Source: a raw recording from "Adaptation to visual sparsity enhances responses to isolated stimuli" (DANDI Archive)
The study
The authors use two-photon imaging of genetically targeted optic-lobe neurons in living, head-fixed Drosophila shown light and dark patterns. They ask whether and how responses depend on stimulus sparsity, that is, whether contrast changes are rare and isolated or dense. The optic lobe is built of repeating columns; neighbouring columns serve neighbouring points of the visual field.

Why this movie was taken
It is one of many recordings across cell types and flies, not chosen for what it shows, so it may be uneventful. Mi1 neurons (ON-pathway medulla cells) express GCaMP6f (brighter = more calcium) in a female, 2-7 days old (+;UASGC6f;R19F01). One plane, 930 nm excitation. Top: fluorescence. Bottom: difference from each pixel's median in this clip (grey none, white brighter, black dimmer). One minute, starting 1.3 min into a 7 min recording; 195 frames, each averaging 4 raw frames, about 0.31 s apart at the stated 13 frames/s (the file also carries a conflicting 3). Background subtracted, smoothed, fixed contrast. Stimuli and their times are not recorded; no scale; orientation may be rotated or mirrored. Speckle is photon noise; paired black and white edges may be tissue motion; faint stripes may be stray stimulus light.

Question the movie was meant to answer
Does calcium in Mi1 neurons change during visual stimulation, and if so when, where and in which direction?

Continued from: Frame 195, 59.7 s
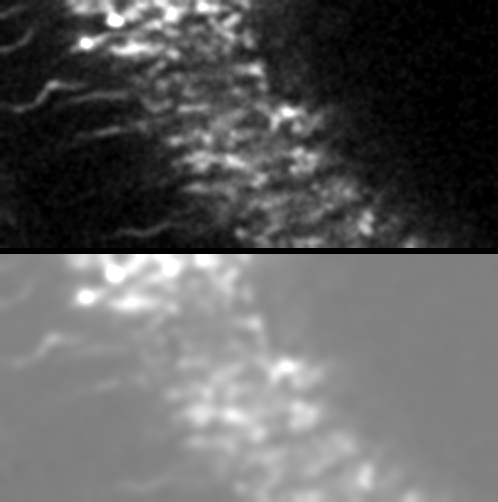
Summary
Mi1 neurons, one per medulla column, are known to depolarise when brightening relieves them of L1's inhibition; calcium entry then accompanies their ON signal to T4. Here, the clip opens on a crest of Mi1 calcium already moving down the band and gone within about a second. Isolated waves then crossed the visible columns in about 0.6 s: upward at 4.9-5.5 s, downward at 12.0-12.6 s, upward at 17.2-17.8 s. Each column cleared its calcium quickly, in the order it had risen, and the population rested for seconds between waves, apart from one far-side knot that brightened alone at 1.5-1.8 and 14.2 s. The three timing maps share one oblique axis, so columns very probably cross the band at a tilt. From about 23.4 to 53.8 s, zones of neighbouring columns switched on and off repeatedly and in no consistent order. After a rest at 54.5-55.4 s, calcium rose across the whole band within about a second and stayed high to 59.7 s while columns traded peaks. Isolated moving bright features, then patterns brightening many places at varying times, would probably produce this sequence.

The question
Partly. Mi1 calcium clearly changes: it rises steeply from rest and returns, column by column. Order is upward at 4.9-5.5 and 17.2-17.8 s and downward at 12.0-12.6 s. From 23.4 s separate zones vary almost independently, with none of the consistent delays of the waves, so a bar or grating drifting along the band at the wave speed is unlikely; motion faster than the frames or across the plane would be missed. Opposite changes in neighbouring columns rule out tissue motion or focus shift as the main cause. Levels below median match the quiet periods, so inhibition is not shown. Visual drive is probable because the waves are ordered, reversible and similarly fast, but without stimulus times neither its cause nor any effect of sparsity can be established.

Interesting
1. The same Mi1 columns responded in both sweep orders, over similar times. Typical peak excess was about 4.7, 7.0 and 5.6 times rest for the upward, downward and upward waves, so the two upward waves differed almost as much from each other as one did from the downward wave. Mi1 may report local brightening whatever its direction, leaving direction to T4. Moderately sure, from few sweeps; test with timed bars in several directions.

2. Isolated waves raised calcium far more than the individual peaks of the 23-54 s period (median peak excess about 1.8 times rest), yet the last seconds were both dense and high. Dense contrast might recruit inhibition that trims each response; silencing the GABAergic feedback cell C2 enhances Mi1's ON peak in other work (PMC13211874). Smaller, briefer or weaker features would also do it. Unsure; test by changing only stimulus density at fixed contrast and patch size.

3. One far-side knot in the middle columns brightened again about 1.5 s after each of the two downward waves, while its neighbours stayed near rest. It could be a late response of one cell or a small trailing feature. Unsure, from two weak events; test with repeated downward bars and single-cell labelling.

